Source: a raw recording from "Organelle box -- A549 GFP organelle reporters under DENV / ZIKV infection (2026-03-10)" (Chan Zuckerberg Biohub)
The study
Live A549 human lung adenocarcinoma cells, each well carrying one GFP-tagged organelle marker, were imaged in 3D every 6 h on a spinning-disk confocal in two uninfected wells, a Dengue-virus well and a Zika-virus well. The collection allows organelles and cell shape to be compared across these conditions.

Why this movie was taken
It is one field of uninfected control well B2, one of 31 uninfected fields with this marker (wells A2 and B2); no virus was added. Left panel: GFP-tagged H2BC21, a chromatin marker, as a maximum projection that may not span the cells' whole depth. Right panel: label-free phase of the same field, one plane, reconstructed from brightfield. Scale 0.353 µm per pixel. There are only 4 frames, at 0, 6, 12 and 18 h after the first, so cells can move, divide or detach unseen between frames. GFP is shown with gamma 0.7 and fixed contrast; the brightest parts can saturate. Bleaching, drift and focus are not corrected. The field was not chosen for what it shows and may be uneventful. Fields of one well may overlap and are not independent replicates.

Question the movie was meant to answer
Without virus, what do the nuclei (number, shape, brightness, chromatin texture) and the cells in phase look like at each time point, and does anything change over 18 h?

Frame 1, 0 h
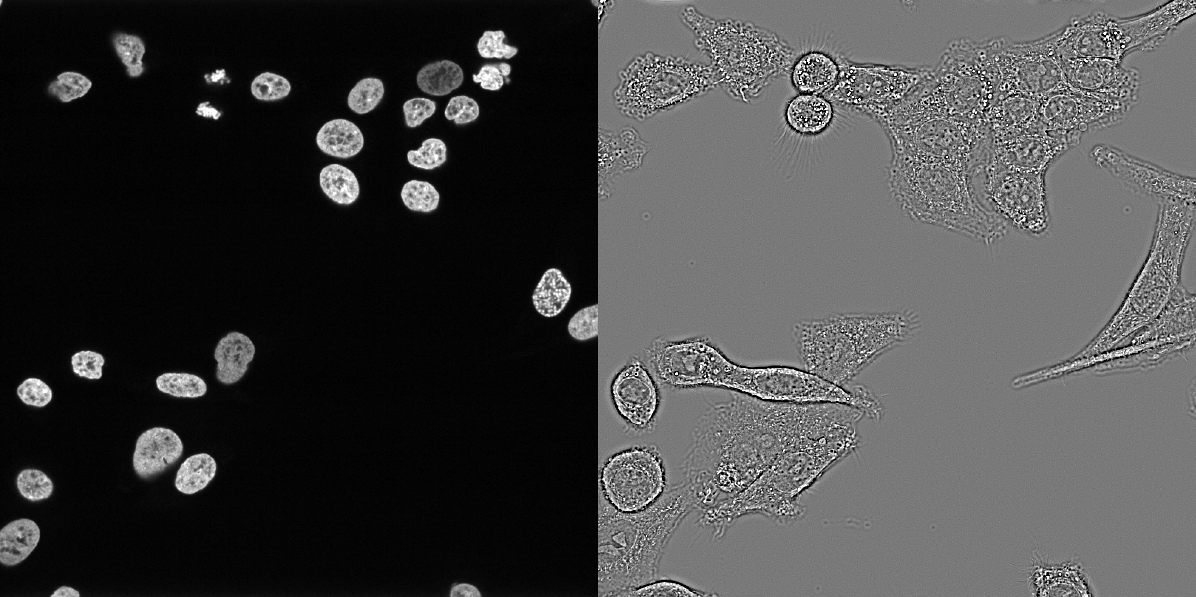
These are A549 lung adenocarcinoma cells, an epithelial line that spreads, crawls and divides on the substrate. GFP-tagged H2BC21, a core histone H2B, is built into nucleosomes, so its signal follows DNA packing: even in open interphase chromatin, excluded from nucleoli, and intense when chromosomes condense. Without virus, this well shows the baseline of cycling, movement and spontaneous death against which Dengue and Zika effects can be judged.

The population is sparse and actively cycling. About 27 chromatin bodies are visible, counting those cut by the field edge, and most are smooth oval interphase nuclei with dark nucleolar gaps. Two touching round cells, still tethered by radiating retraction fibres, each hold a small, dense, ragged chromatin mass, so they are most likely sisters finishing mitosis. At the far side of the same upper group, about 100 µm away, a pair of bright, lobed nuclei with small side bodies lies in already flattened cells; they may be recent daughters with imperfectly re-formed nuclei, though abnormal or dying nuclei are possible. One coarsely granular nucleus in a still elongated cell could be entering prophase.

One large nucleus is much dimmer than its neighbours, probably reflecting uneven tag expression. The cells range from a cohesive island with thin ruffled edges to isolated spindles; one rounded cell keeps an interphase-like nucleus, so rounding alone does not mean mitosis.

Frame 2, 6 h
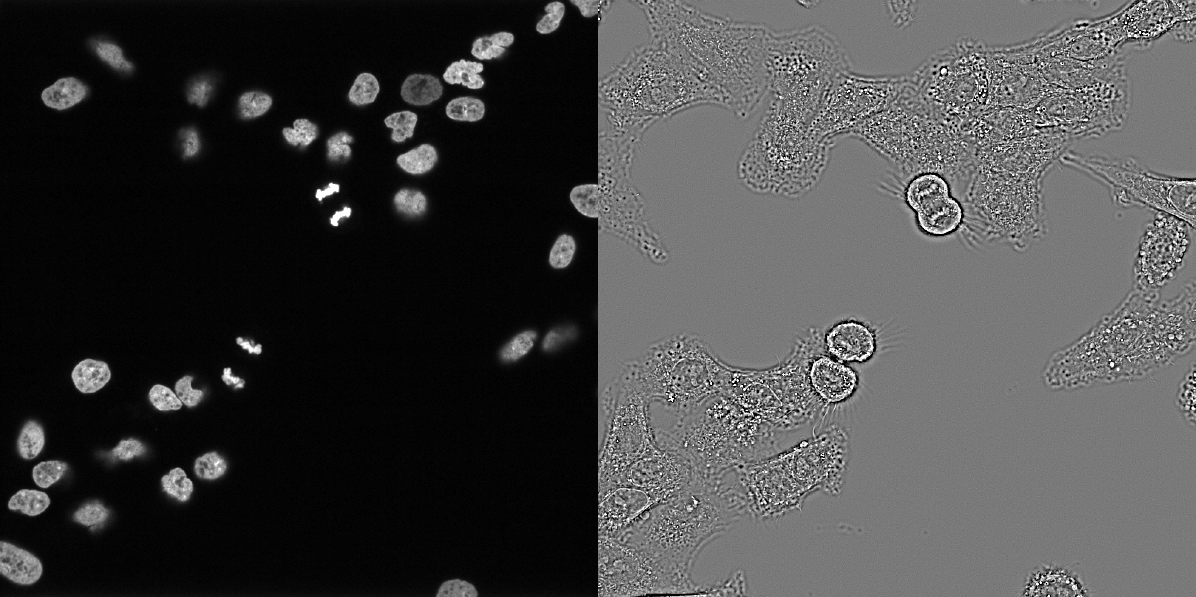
The population is proliferating: visible chromatin bodies rise from about 27 to 37, although movement across the field edge adds to this. At the lower edge of the upper island, two large nuclei have given way to two smaller lobed nuclei and a pair of compact, parallel chromatin plates. Most likely both cells entered division, one finishing before the other. The plates, about 10 µm apart, lie in rounded cells joined at a deep furrow, so anaphase is ending as cytokinesis pinches the cell. A second rounded pair, near where a large nucleus lay, has ragged masses about 13 µm apart and is probably in telophase. The rest of the lower island has probably divided too, out of sight between frames: its visible bodies rise from 9 to 13, and its largest nucleus has been replaced by smaller ones.

The first frame's round sisters have apparently re-spread, with open chromatin in flattened cells, supporting mitotic exit. The bright lobed pair persists inside the island without fragmenting, which favours misshapen daughters over dying cells. The granular nucleus is gone, and two nuclei nearby could be its daughters, but the gap prevents tracing. The dim nucleus stays dim, consistent with stable cell-to-cell expression differences.

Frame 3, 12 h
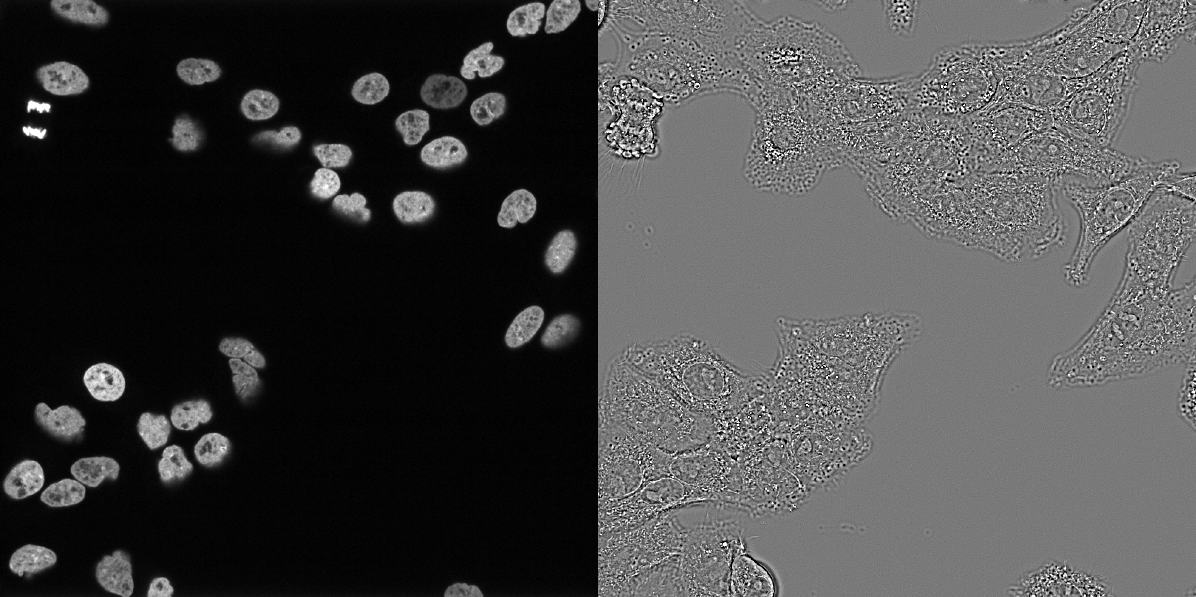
Both dividing pairs have completed mitosis and returned to interphase, while another cell is separating its chromosomes and already cleaving. In the lower island, the ragged telophase masses have apparently become two pale, closely apposed nuclei with clefts. Their cells have flattened and now form a broad protruding edge. Chromosomes have decondensed and adhesion has recovered within six hours, but the folds suggest uneven nuclear reassembly or crowding. The upper plates are probably now a compact bright nucleus and a lobed neighbour, also in re-spread cells.

At the left border, two intense parallel chromatin plates about 9 µm apart lie in one hourglass-shaped cell still held by fine retraction fibres. Its waist has narrowed to about 11 µm between lobes about 17 µm wide, so cytokinesis has begun during late anaphase, though the halves remain broadly joined. The surface of both lobes is covered in blebs, unlike the smooth dividing cells six hours earlier; strong cortical contraction probably pushes them out, and the paired chromosome sets argue against apoptotic blebbing. Its mother probably lay partly outside the field.

Visible chromatin bodies rise only slightly, from 37 to about 40, with edge crossing contributing. A spindle cell on the right has apparently crawled inward with its nucleus. No clearly pyknotic or fragmented nuclei appear, and the dim nucleus remains dim.

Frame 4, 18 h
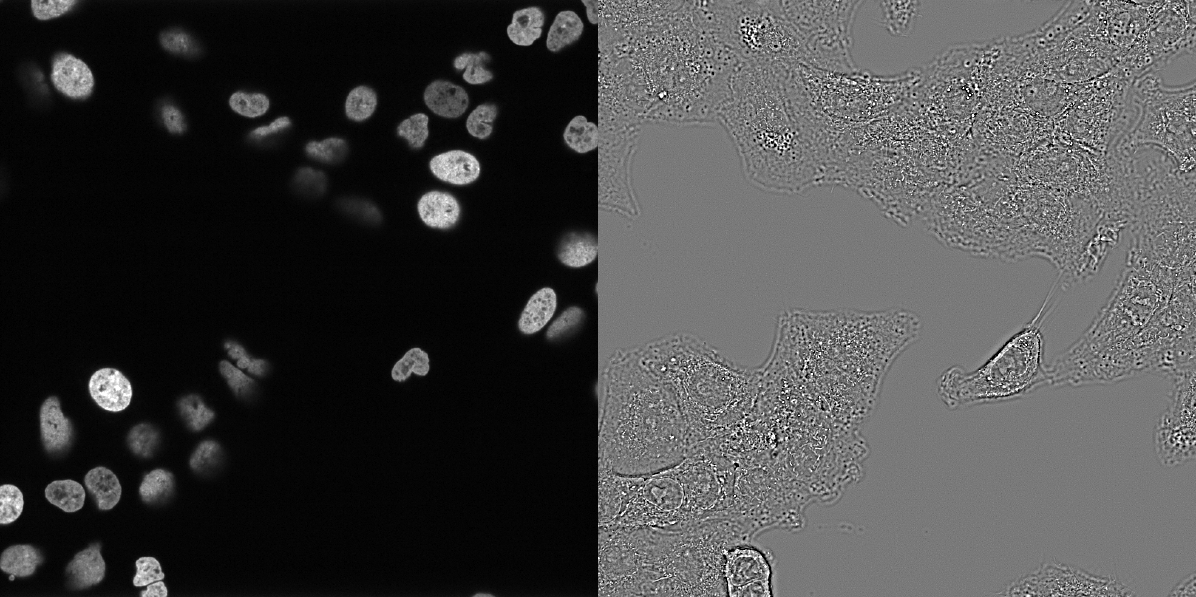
The left-border anaphase cell has left mitosis, and no condensed chromosomes remain in view. Its paired plates and cleaving, fibre-tethered body are gone, and flattened cytoplasm now occupies the border. Faint nuclei nearby could be its daughters, but they cannot be traced.

On the right, the spindle cell has apparently left its place between the upper island and the right-hand sheet, carrying its nucleus about 67 µm into the cell-free gap, a net 11 µm/h. It ends with a ruffled front and thin tail strands reaching back to the island's edge near where it stood, while island and sheet have met behind it. Its cleft nucleus is now sharply bent, probably by cytoskeletal forces during migration, yet its chromatin remains open rather than pyknotic.

Several nuclei, including the apparent upper daughter pair, have become faint and blurred in still-spread sheets. They probably lie outside the captured depth, so this is not evidence of histone loss or death. A few sharp nuclei instead enlarge by about 15% and brighten by about 20%, while sharp neighbours fade; growth and added H2B before another division are plausible, but focus could contribute. Visible bodies number about 43, including arrivals at the edge, so growth continues modestly without obvious death.

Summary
Uninfected A549 cells cycle between flattened, adherent interphase and brief rounded mitosis, and crawl as sheets or single cells. H2BC21 follows this cycle because nucleosomes pack tightly as chromosomes condense and loosen after mitotic exit. At 0 h, two fibre-tethered round cells were probably sisters finishing mitosis. By 6 h they had apparently re-spread; a late-anaphase pair was undergoing cytokinesis at the upper island, a probable telophase pair lay in the lower one, and other lower-island divisions had probably passed unseen. By 12 h both pairs had returned to interphase as flattened, often lobed nuclei, while a blebbing left-border cell in late anaphase was already furrowing. By 18 h it had left mitosis and no condensed chromosomes remained. Visible chromatin bodies rose from about 27 to 37, 40 and 43, through division plus traffic across the field edge. The islands spread and met more neighbours, and between 12 and 18 h one spindle cell apparently moved about 67 µm into the gap. No clear death was seen.

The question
The movie answers partly. At every time point most nuclei are oval with open, granular chromatin and dark nucleoli, alongside a lobed minority; cells are mostly flat, with ruffled edges or spindle shapes. Rounded or cleaving cells with compact chromatin mark mitosis at 0, 6 and 12 h. Counts rise most from 0 to 6 h, and cells cover about 42, 48, 54 and 61% of the field. No fragmented or clearly pyknotic nuclei appear. Brightness differs between cells throughout. Median interphase signal falls by about half over 18 h as edges blur, and it also falls in the two other uninfected fields compared, so focus, depth or bleaching probably outweigh biology; yet a few sharp nuclei enlarge and brighten from 12 to 18 h. Six-hour gaps prevent measuring division rate or excluding unseen deaths, and one field cannot define the baseline.

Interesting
1. Lobed or cleft nuclei are common without virus, and occur in another uninfected well. The bright pair at 0 h stays misshapen at 6 h, what appears to be one of them is still lobed at 12 and 18 h, and the probable lower daughters are cleft at those times too. Uneven nuclear reassembly, aneuploidy or crowding could explain this. The shapes are clear, the cause is not. Lamin staining, chromosome counts and imaging every few minutes from anaphase would test it.

2. At the lower edge at 18 h, two touching nuclear bodies seem to share one compact cell. This could be failed cytokinesis, recent daughters or one lobed nucleus. Confidence is low, as the field edge cuts the cell; a membrane label with full-depth stacks would decide.

3. The cell that entered the gap has a sharply bent nucleus and a trailing tail. Bending may reflect actomyosin pulling during detachment, although its nucleus was already cleft at 12 h. I am fairly confident of the movement, since the tail points back to where the cell stood, less so of the cause. Faster imaging with actin and lamin labels, with and without myosin II inhibition, would test whether bending follows contractility.

